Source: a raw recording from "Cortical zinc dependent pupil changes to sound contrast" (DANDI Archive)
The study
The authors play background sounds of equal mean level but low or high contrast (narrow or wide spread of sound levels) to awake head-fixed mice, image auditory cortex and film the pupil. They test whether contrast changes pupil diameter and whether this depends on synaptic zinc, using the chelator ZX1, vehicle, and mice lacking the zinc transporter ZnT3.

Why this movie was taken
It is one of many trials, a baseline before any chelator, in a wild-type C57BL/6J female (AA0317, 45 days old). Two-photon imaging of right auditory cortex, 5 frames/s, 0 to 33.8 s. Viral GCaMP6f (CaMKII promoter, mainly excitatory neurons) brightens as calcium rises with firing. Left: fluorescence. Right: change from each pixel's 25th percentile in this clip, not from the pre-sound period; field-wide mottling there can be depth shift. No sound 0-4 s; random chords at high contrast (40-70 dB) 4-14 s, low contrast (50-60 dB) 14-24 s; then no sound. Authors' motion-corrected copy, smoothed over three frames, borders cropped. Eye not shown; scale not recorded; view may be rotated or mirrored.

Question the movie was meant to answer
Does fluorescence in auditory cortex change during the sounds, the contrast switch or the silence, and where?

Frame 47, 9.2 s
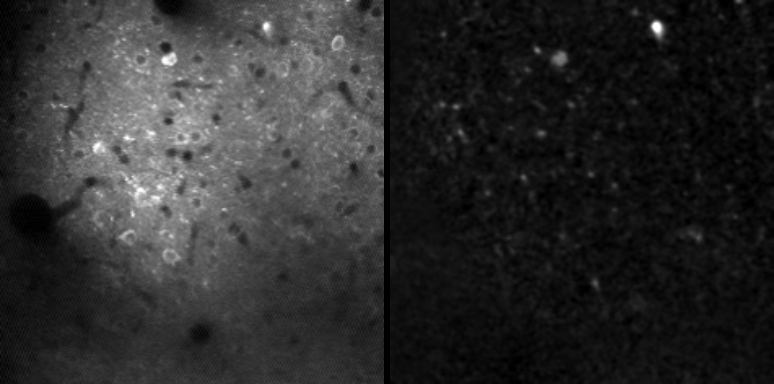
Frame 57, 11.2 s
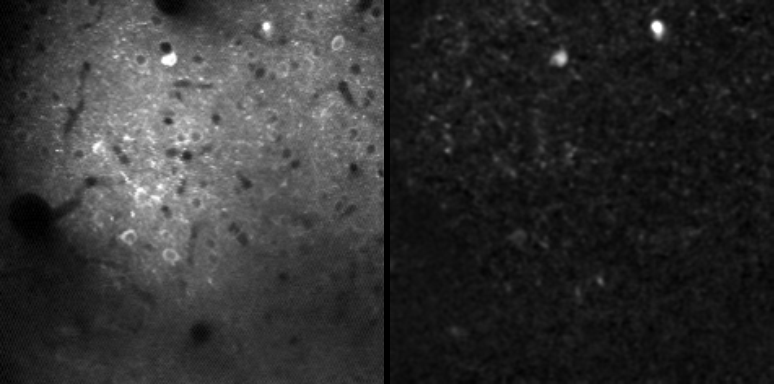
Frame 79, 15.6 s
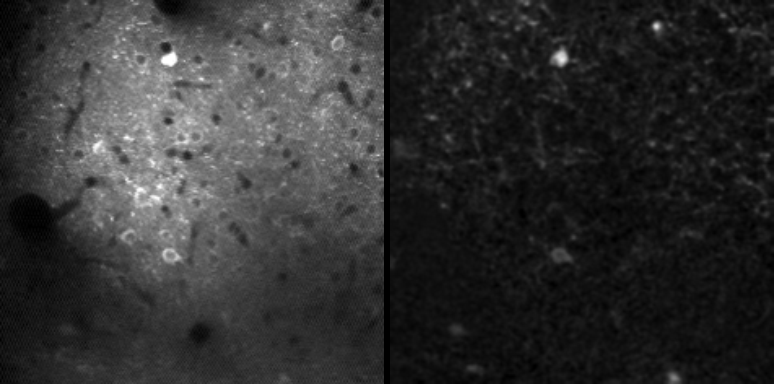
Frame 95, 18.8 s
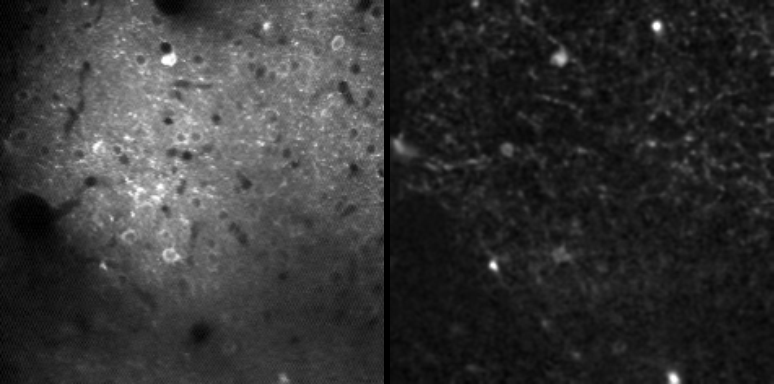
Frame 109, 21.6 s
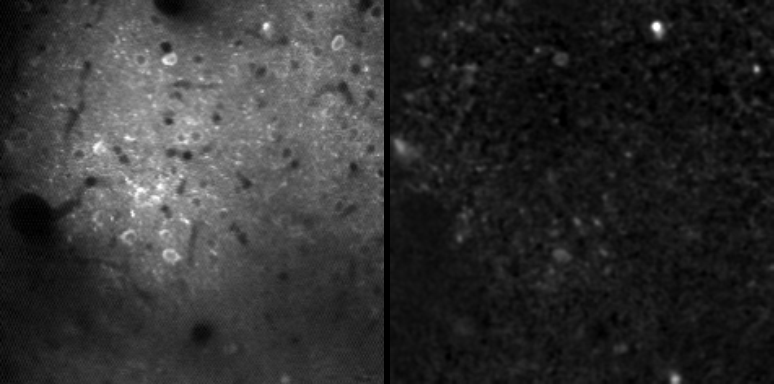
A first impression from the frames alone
One neuron stays active for most of the chords and falls to rest after offset. Frames show: it rises from 6.4 s, peaks at 10.6 s, weakens from before the switch to about 16.4 s, recovers and falls steeply across 24 s, reaching rest within about 1.5 s. Established knowledge: such a plateau outlasts one GCaMP6f transient, so repeated firing is likely. Inference: sustained chord drive with slow gain change, or a state-dependent discharge that happened to end at offset. The two-second delay from onset argues against a simple onset response.

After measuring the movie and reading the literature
Late-starting cell goes quiet when sound stops
In one sound trial, one mouse auditory-cortex cell stayed dark for about two seconds after the chords began, was active on and off for most of the remaining sound, and stopped within about 0.2 seconds of the sound ending; whether the sound controlled it cannot be settled from one trial.

What could not be tested comes first. Whether sound controls this cell needs the same cell on repeated trials; only one trial is available.

A compact cell body with a short process, near the top of the field, is dark through the opening silence and for about two seconds after the chords begin. It then rises from 11 baseline SD at 6.4 s to 84 SD at 10.8 s, and its process brightens with it. It fades from about 11 s, before the switch to low contrast at 14 s, rebounds at 15 s, reaches its lowest point near 16.2 s, and recovers in bursts until the sound ends. Background, motion and image similarity do not follow it. The display clips the brightest seconds but does not set the time course, and smoothing over three frames blurs edges by only about 0.2 s. The first reader's description is right, except that this is a train of events and not one plateau.

The estimated input last appears at 23.6-24.0 s whatever decay constant is assumed, then stays low while the signal relaxes with a time constant of 0.62 s. This fits a stop at sound offset. However, with decay constants of 0.55-0.7 s or more the input also falls near zero around 16 s, and around 14.2 s, while sound continues. One coincidence with offset, in a cell chosen for it, is modest evidence.

The group evidence is mixed. Across six movies, 14 of 464 sites that had been active for at least five seconds lose half their signal at 24 s, against about three expected at random times (p < 0.001); the other five movies alone give nine against about two (p = 0.005). The contrast switch gives one against three. With a three-second criterion the excess is borderline or absent (p = 0.02-0.14). Of 93 long plateaus only 10 end at 23.8-25.2 s, none in three of the movies, and 24 lie wholly in silence. One bright cell in another mouse with the same sound order is similar, starting near 8 s and ending near 24.4 s with a slower decay.

I therefore put sound-sustained activity at about 50%, and spontaneous or state-related discharge at 38%. 'Slow gain change' is not supported: the decline precedes the switch, and published gain adaptation takes tenths of a second or less. The pupil explains little, on few bins.

The nearest paper opened shows late and sustained responses to 100 ms tones in awake rats. What remains new is only the seconds-long delay and duration under continuous chords, in one cell with one close counterpart. The source paper could not be opened.

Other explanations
1. Spontaneous or state discharge that happened to end at offset: 0.38. FOR: late start; decline 3 s before the switch; two pauses in sound without any sound change; 24 of 93 long plateaus wholly in silence, and only 10 of 93 end at 23.8-25.2 s; main (58,172) runs 5.8-21.4 s. AGAINST: end within about 0.2 s of offset (about 1-2% for one random end in 30 s, but the cell was picked after seeing it, and pauses give it several chances); group excess at 24 s for long-active cells.
2. Arousal or movement at offset silences the cell: 0.1. FOR: field brightens at 24.2-24.4 s; pupil 102 to 121% at about 22 s. AGAINST: the cell stays strongly active at 22-24 s with the pupil already large; pupil correlation small, on few bins. Movement was not recorded here.
3. Depth shift, motion, bleaching, display or smoothing: below 0.02.
Separate question, the dip around 14-16 s: contrast adaptation is unlikely (about 0.05), since the decline starts near 11 s and published time constants are about 0.05-0.3 s.

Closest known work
NEAREST: PMC2214813 (passages opened), awake rat auditory cortex, cell-attached. Same: single neurons with late-onset or sustained sound responses. Differs: 100 ms tones, so late means tens of ms. Left as new: only the delay of about 2 s and the 17 s duration under continuous chords, in one trial. It cites Wang et al. 2005, sustained firing to preferred stimuli (seen only as a reference).
PMC7431571 (passages opened): marmoset; sustained profiles common (254 of 332 analysed excited units), ramping rare; those units outlast the sound, this cell does not.
PMC13725235 (passages opened): awake mice; onset, sustained and offset responses in the same neuron; 1 s between sound onsets.
PMC7459331 (passages opened): prolonged bursts in about 5% of layer 2/3 cells to trained sounds; no training is recorded for this mouse.
PMC10412650 (passages opened) and PMC6230796 (passages opened): random chords and contrast gain control; gain changes much faster than this dip.
PMC10514716 (passages opened): synaptic zinc; not this finding.

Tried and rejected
Depth shift, motion, repeated frames and neuropil: rejected. Clipping: affects the tops only. Assumed decay constant: the stop time is stable at 23.6-24.0 s for 0.4-1.1 s. Pupil as driver: weak. Contrast switch as cause of the dip: decline begins 3 s earlier, and few long-active cells fall at 14 s in any setting.
Results against the reading: a count of all falling cells at 24 s, with no duration condition, was not exceptional in any movie; the 3 s criterion is at best borderline; simple counts of plateau ends show as many near 20.4-21.8 s (11) as at 23.2-26.0 s (8-9 per window). The 5 s criterion was set before the sweep, but after seeing this cell. False sites mirror one bright cell in other6; 14 were removed for a check.

